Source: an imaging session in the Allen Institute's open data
# A few synapses tell a visual neuron that the world has stopped, but the cell seldom fires

A mouse is running, and the stripes on a screen stream past in step with its feet. For a third of a second they freeze or vanish. On one dendrite of one neuron in its primary visual cortex, a synapse answers with a surge of glutamate on 55 of 60 such occasions. Calcium rises under that synapse, and under a second one 11 µm away. The rest of the branch gains little, and the cell body usually stays silent.

If the stripes rotate instead, a mostly different set of synapses becomes active, scattered over many branches, and the neuron fires about three times out of four. This cell therefore receives news that its output hardly shows. The news is also not purely an error message, because the same synapse responds when the mouse brings the stripes to rest by stopping.

## The system and the experiment

Some neurons in layer 2/3 of mouse visual cortex fire when visual flow halts during running (Keller and colleagues, 2012). In one account they compute a prediction error, subtracting the motion seen from the motion that running predicts (Jordan and Keller, 2020). In another they prefer slow motion, and running amplifies their response (Muzzu and Saleem, 2021). Whether such amplification is enough is disputed (Vasilevskaya and colleagues, 2023). These accounts rest mainly on recordings from cell bodies. Here, part of one neuron's input is visible together with its output.

The neuron lay 106 µm deep in the left visual cortex of a 15-week-old male mouse. Its depth and spiny dendrites suggest an upper layer 2/3 pyramidal cell. It carried a green glutamate sensor, iGluSnFR4f, and a red calcium sensor, RCaMP3. Both were imaged about 160 times a second in two planes, one through the cell body and one 29 µm above it. These held 72 active glutamate sites, 48 in the lower plane and 24 in the upper. Each is probably one synapse or a few close neighbours, out of the thousands such a cell receives.

The session lasted 72 minutes and involved no task. For 26 minutes the running wheel drove a grating. This flow was interrupted 140 times, for 0.35 seconds each, by a halt, a blank screen, or a grating rotated by 45° or 90° and drifting at a fixed two cycles per second. The mouse was running for 114 of these. Before and afterwards it saw series of brief gratings in random order. Last came a prerecorded replay of flow, a film of striped noise shown twice, and small patches that map receptive fields.

Glutamate responses below are percentages of a site's average brightness, corrected for red light leaking into the green signal, with standard errors across trials. A firing event is a sudden calcium rise in the cell body and dendrites, presumably one spike or a burst. All measurements come from this one cell.

## Loss of flow and rotation arrive mostly at different synapses

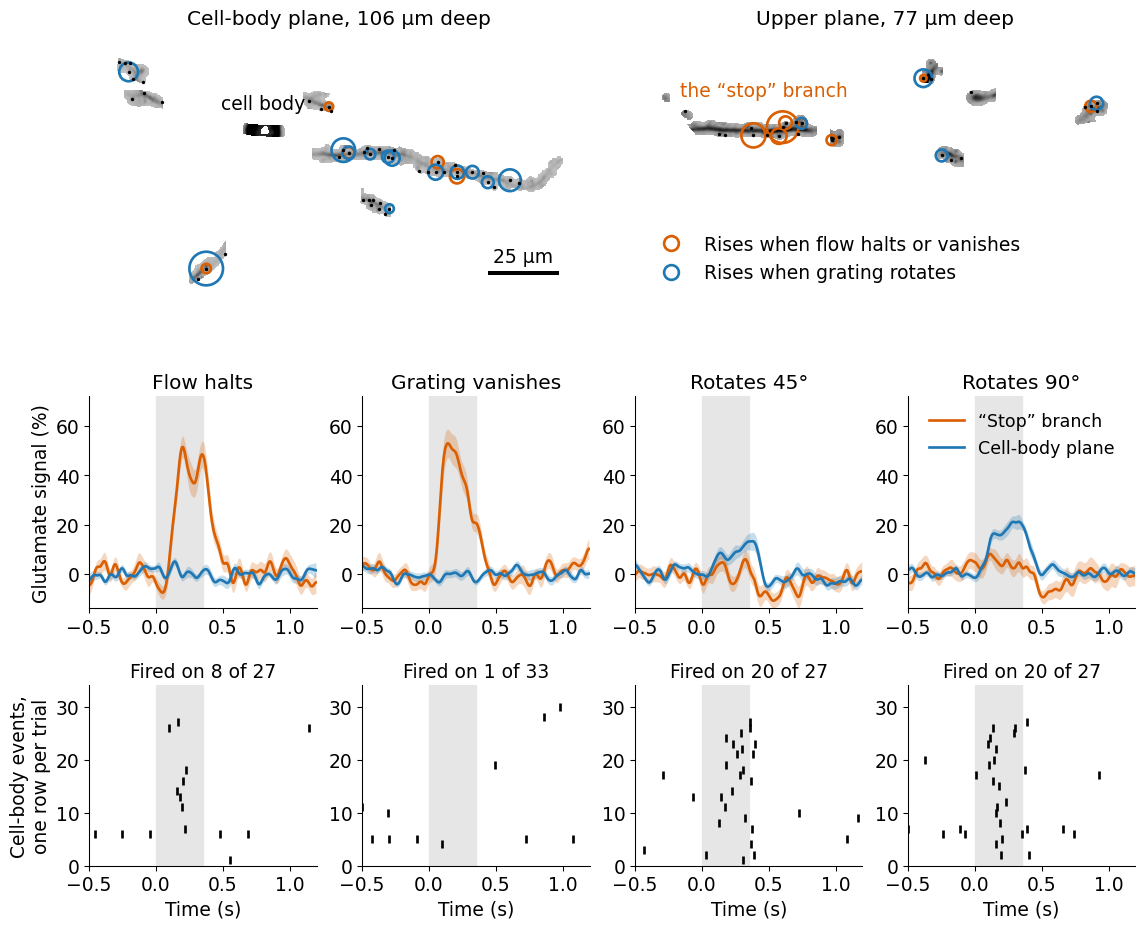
The maps show the imaged pieces of the neuron, with larger circles for larger responses. Below them are the glutamate and firing evoked by each interruption during running.

Loss of flow, whether by halt or by blank, raised glutamate at 13 of the 72 sites and lowered it at five. Rotation raised it at 17 sites on eight stretches of dendrite. Four sites rose for both, about the overlap expected by chance. Across sites, halt responses resembled blank responses (correlation 0.74), and the two rotations resembled each other (0.67). Loss of flow and rotation did not (0.05). The divide rests largely on the two strongest loss-of-flow synapses. Without them, halts resembled blanks (0.41) little more than loss of flow resembled rotation (0.30).

Both synapses lay on one branch in the upper plane, called here the stop branch. Its 13 sites, spread over 45 µm, together rose by 37 ± 3% when flow was lost and by 3 ± 1% on rotation. Dendrites in the cell-body plane did the reverse, with 0 ± 1% for loss of flow and 13 ± 1% for rotation. Neither running speed nor brain movement changed measurably when the flow was lost.

One bright synapse dominated. It rose by 147% for halts and 133% for blanks, supplying about 70% of the branch's response and two thirds of the net response of all 72 sites. It reached half its peak 95 ms after the grating vanished and 130 ms after it froze. The cell-body plane took 105 ms to do the same after a 90° rotation, so the stop signal arrives about as promptly as ordinary vision.

The rest of the branch leaned only weakly the same way. Sites more than 5 µm from the strongest synapse rose by 9% for halts and 14% for blanks, but also by 8% for the 90° rotation. Six of the branch's 13 sites responded to loss of flow, against seven of the 59 elsewhere. Two of the six lie close enough to be catching spillover, and without them the excess could be chance.

The likely explanation is that different presynaptic cells carry the two signals. Axons with similar activity may have gathered on this branch, or one axon may contact it twice. A single branch, picked out because it responded, cannot establish clustering or a rule about upper and lower dendrites.

## The stop signal enters the dendrite and stays local

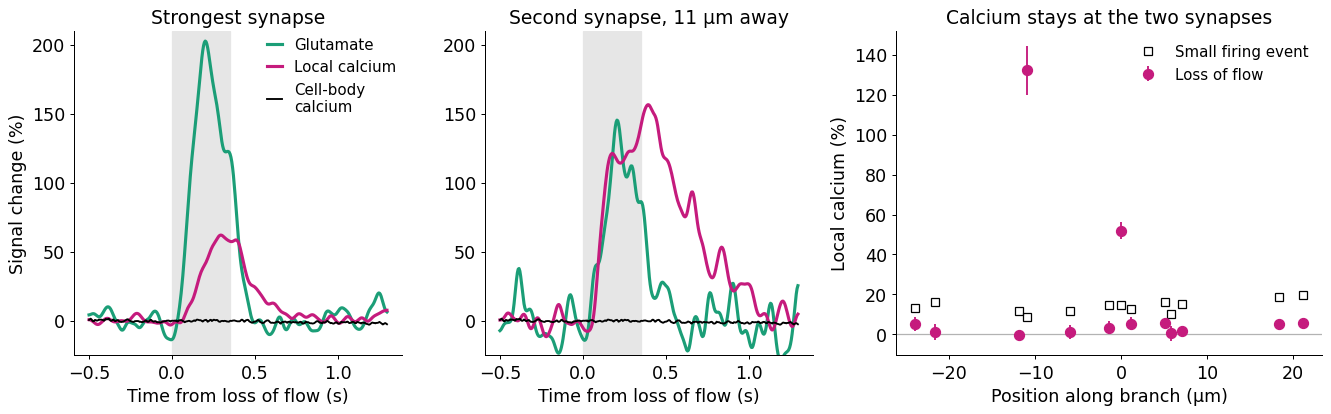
Glutamate near a dendrite could be meant for another cell. Calcium inside the dendrite shows that this neuron received it. On 42 losses of flow with no firing, calcium rose by 52 ± 4% at the strongest synapse and by 132 ± 12% at the second. Glutamate peaked at about 200 ms at both. Calcium peaked later, at about 290 and 395 ms, and outlasted the glutamate, which light leaking between the two colours would not do.

The other 11 sites on the branch gained 6% or less, including those lying between the two active synapses. They were able to report calcium: even a small firing event raised it by 9 to 20% at all 13 sites. The two synapses thus produced local signals several times larger than a small firing event does, with no sign of a spike spreading along the branch.

Such coupling was common across the cell. At 49 of the 72 sites, local calcium reliably followed the site's own glutamate, whereas it seldom followed glutamate on other stretches of dendrite.

The probable route is through NMDA receptors, which admit calcium into a spine whose narrow neck then confines it. That mechanism is known from other work and was not tested here. Because spine calcium drives plasticity, these synapses could be changing in response to events that the cell's firing scarcely registers. That is a guess.

## The cell fires for rotated stripes, even when they are no surprise

During undisturbed running, the neuron fired in 7% of 0.4-second windows. After blanks it fired on 1 of 33 trials. After halts it fired on 8 of 27, clearly above chance, but these events were small, with a median calcium rise of 17%. Each rotation made it fire on 20 of 27 trials. For 45°, the median rise was 45%. Rotation also slowed the stripes, but unrotated stripes at that speed made the cell fire in only about one window in five.

Summed over all sites, glutamate rose by 7% for blanks and 8% for the 45° rotation, but the strongest stop synapse supplied most of the first figure. Without it the sum rose by only 2% for blanks and 3% for halts, against 8% and 15% for the two rotations. Rotation may therefore succeed because it brings the whole cell more input, or because that input is spread more widely.

Firing through the rest of the session also followed distributed input. Around 966 isolated events, summed glutamate formed a bump about 8% high and 150 ms wide, which began before the calcium rose. Twenty-five sites increased reliably just before firing. The strongest stop synapse was not among them (1 ± 1%). Probably a few active synapses cannot bring this cell to threshold. Inhibition, which neither sensor sees, could also hold it back.

Rotations did not need to be surprising to work. When the 90° grating appeared in a random series, the running mouse's neuron fired on 30 of 49 trials, close to its rate for the rare interruption. The 45° grating succeeded on 5 of 29 trials in one such series and 12 of 13 in another, a range too wide to show whether surprise adds anything.

## The stop synapse also responds when nothing is wrong

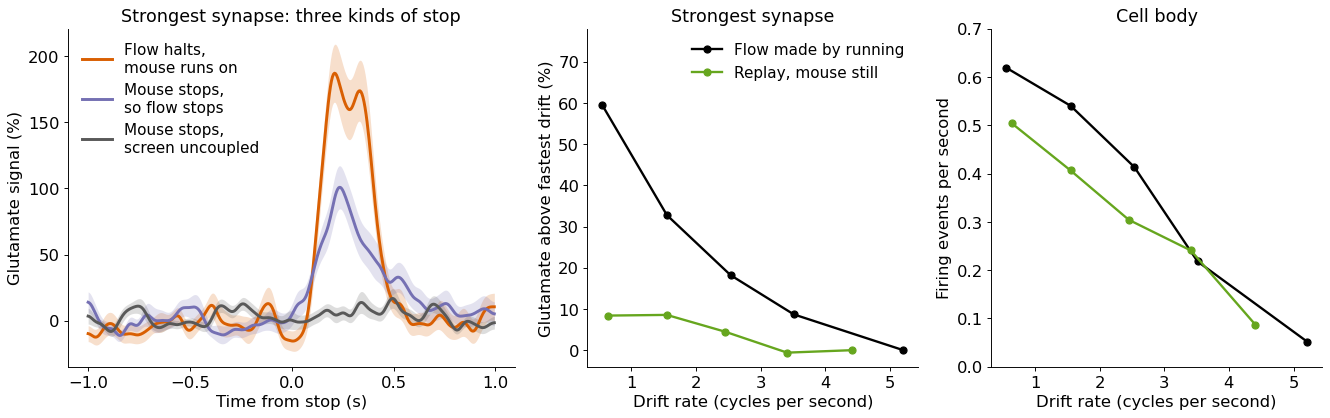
A pure error signal should be silent when a mouse stops and the world stops with it. The mouse made 44 abrupt stops of its own while it controlled the grating. The strongest synapse answered with a rise of 70 ± 11%, against 144 ± 18% for imposed halts measured from the same baseline. Calcium at the second synapse also rose for the mouse's own stops, by less than half as much as for halts.

The act of stopping was not the cause. In 52 stops made while the screen was independent of the wheel, the strongest synapse rose by only 7 ± 4%. It needed the picture to slow down.

This input has ordinary visual preferences as well. While the mouse drove the stripes, the synapse's signal was about 60 percentage points higher when they crept at under one cycle per second than when they passed at over four. The gap was nearly 90 points just after fast flow and 35 during steady creeping, but under 10 during replay. In the opening series of gratings, the synapse responded to the same stripes at one particular phase of their cycle. It also responded when a stationary grating disappeared (47 ± 10%). Both responses were much weaker in the later series.

The synapse's behaviour during normal running predicted which halts would be more effective (correlation 0.52). It predicted about half of their average size if the effects of present and recent speed simply add, and two thirds to nine tenths if they can amplify each other. Both descriptions fit normal running.

Some results resist a simple visual reading. The slower half of halts, which matched the mouse's own stops in speed, still gave 115 ± 29%. The end of a brief drifting grating evoked nothing (0 ± 6%), although the disappearance of sustained, self-made flow evoked a surge. Halts during replay gave only 32 ± 12%.

None of these gaps proves prediction. Imposed halts were instantaneous, which no real stop is. Sustained flow allows adaptation that a brief grating does not. The replay was slower, held just eight halts, and found the mouse standing still.

The most economical reading is a presynaptic cell that prefers slow stripes and rebounds when fast ones end. At least half of its halt response, and possibly nearly all, needs no mismatch. Any remainder could be prediction error or a response to abruptness.

## The mouse's own running makes the stripes too fast for this cell

The neuron shared that taste for slow motion. It produced 0.57 events per second when the grating drifted at 0.1 to 2 cycles per second, and 0.05 above four. A stationary grating, seen mostly during one long rest, gave 0.12. At slow speeds the cell fired at a preferred position of the stripes, as a simple cell does.

Typical running drove the grating at 4.4 cycles per second, where the cell was nearly silent. That looks like cancellation of self-generated input. Yet firing also declined during replay with the mouse motionless, from 0.43 events per second at slow drift to 0.21 above three cycles per second. Tuning for speed is the likelier cause, although the replay exceeded four cycles per second for only about ten seconds, too little to exclude added suppression. Speed tuning may also explain the modest firing after halts, since the cell fired after 8 of the 44 self-made stops, a rate not reliably lower.

Running did not silence the neuron in general. In the running mouse it produced 1.0 events per second during the film and 0.23 during self-made flow, and its response to the film repeated across showings (correlation 0.42). When the film began, firing rose from 0.2 to 1.1 events per second, before the mouse started to run 26 seconds later. When the film gave way to small patches, firing fell from 0.9 to about 0.1 although the mouse ran on.

## Tuned input falls to a third when the mouse rests

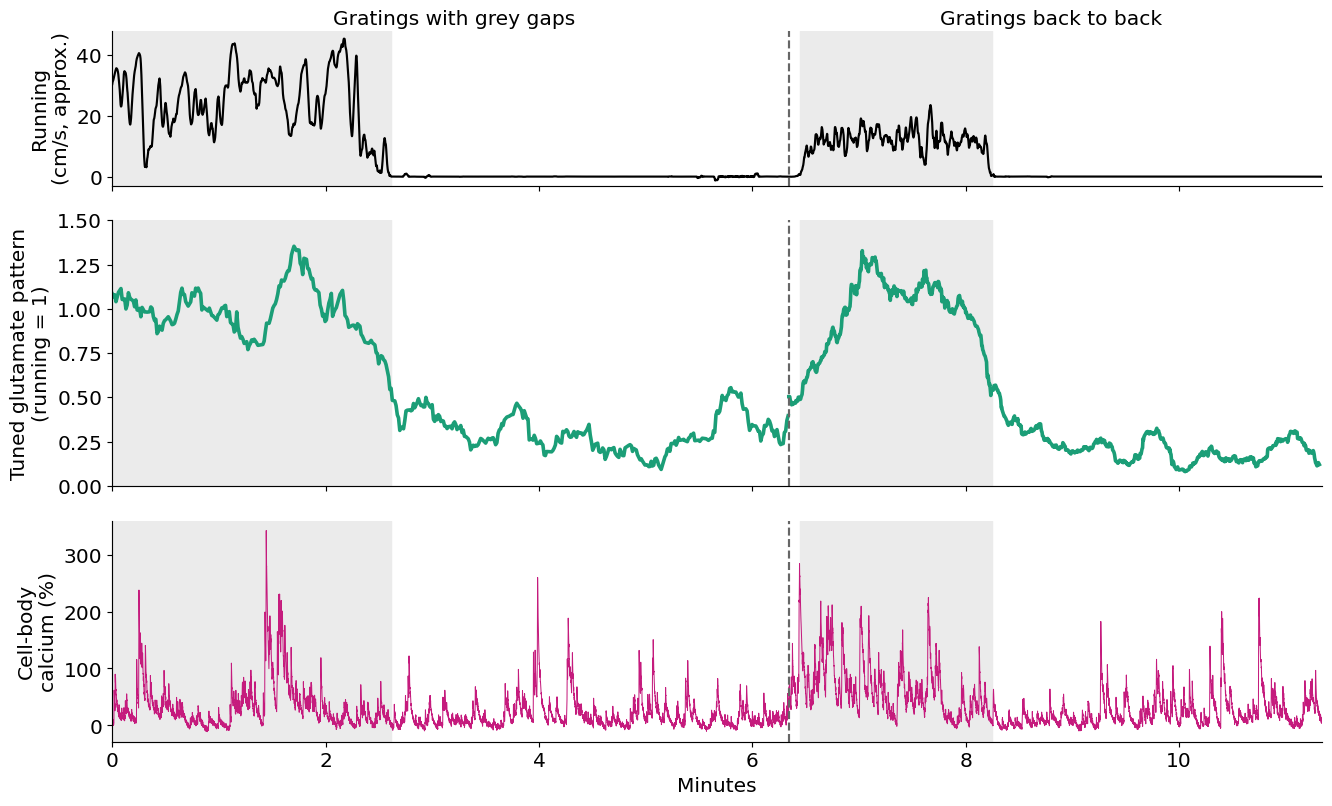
During eleven minutes of gratings the mouse ran (shaded), rested, ran and rested again. Its neuron's inputs followed each change. Among sites found to be tuned earlier in the session, the variation in glutamate across grating directions fell from 23% during running to 8% at rest. It recovered to 26% in the next run and then fell to 8% again. Strongly tuned sites weigh most in this measure; the summed response of all sites to a grating only halved, from 10 to 5%. The figure follows the particular pattern of inputs seen during running, which fell to about a quarter.

With equal numbers of trials, 23 sites were detectably tuned during the first run and eight during the first rest. The second pair gave 34 and 12. Both runs came at the start of a series, but adaptation explains little: in the opening series, when the mouse kept running, tuned input slipped only from 21 to 18%. Bleaching cannot explain a loss that reverses. Loss of focus is unlikely, because the resting red brightness of the same sites differed by less than 10%.

The cell kept firing at rest. Its event rate during gratings fell from 1.5 to 1.0 per second at the first rest, and by a similar fraction at the second. That fall need not be due to rest, because the rate also halved over the opening series while the mouse ran on.

Running is known to amplify visual responses in this area (Niell and Stryker, 2010), and the part played by local inhibitory cells is debated (Pakan and colleagues, 2016). Here a two- to threefold change is already present in the glutamate reaching the dendrites, so it arises upstream of this neuron. The pupil and eyelid were not measured, so drowsiness or changes at the eye could contribute. A change of this size also means that weak responses during replay, in a resting mouse, say little about prediction.

## The inputs agree on place but not on orientation

Twenty-three sites had a receptive field that could be mapped, and 22 of these lay within 20° of a common centre. That centre was near the edge of the mapped area, so some scatter may be hidden.

Their taste in gratings was far more varied. Thirty-nine sites distinguished among the 14 directions, and their favourites covered all eight orientations, with two to eight sites for each. Neighbours within 5 µm were hardly more alike in tuning than sites on separate stretches (correlations of 0.07 and 0.02). The gratings lasted less than one cycle, so responses mix orientation with stripe position, but preferred orientations had shifted by a median of only 12° half an hour later.

In the opening series, every direction raised summed glutamate, by 6 to 15%. The cell's chance of firing ranged much more widely, from 3 to 76%, and loosely followed that input (correlation 0.57). A firing threshold acting on a broad, slightly biased sum would produce such sharpening. The cell's favourites were not fixed, however. They repeated within that series (correlation 0.9) but not in the next (0.05), perhaps because the stripes then started at a different position.

Nine sites responded to none of the gratings, patches, film or interruptions. They were less than half as bright as the others. Only one showed local calcium following its glutamate, against 48 of the 63 responsive sites. They are more likely faint or spurious sites than a class of non-visual input. Nearly every active synapse that could be seen well carried some visual signal.

## What this cell suggests

Judged from its cell body, this is a neuron that likes slow stripes, ignores a blank and answers a halt weakly. Its dendrites show that it receives a fast, reliable report of both, which raises calcium strongly at two synapses and goes little further. Signals resembling mismatch may therefore reach more neurons than fire to them. Whether a neuron passes them on may depend on how many such synapses it has, an idea that needs many more cells to test.

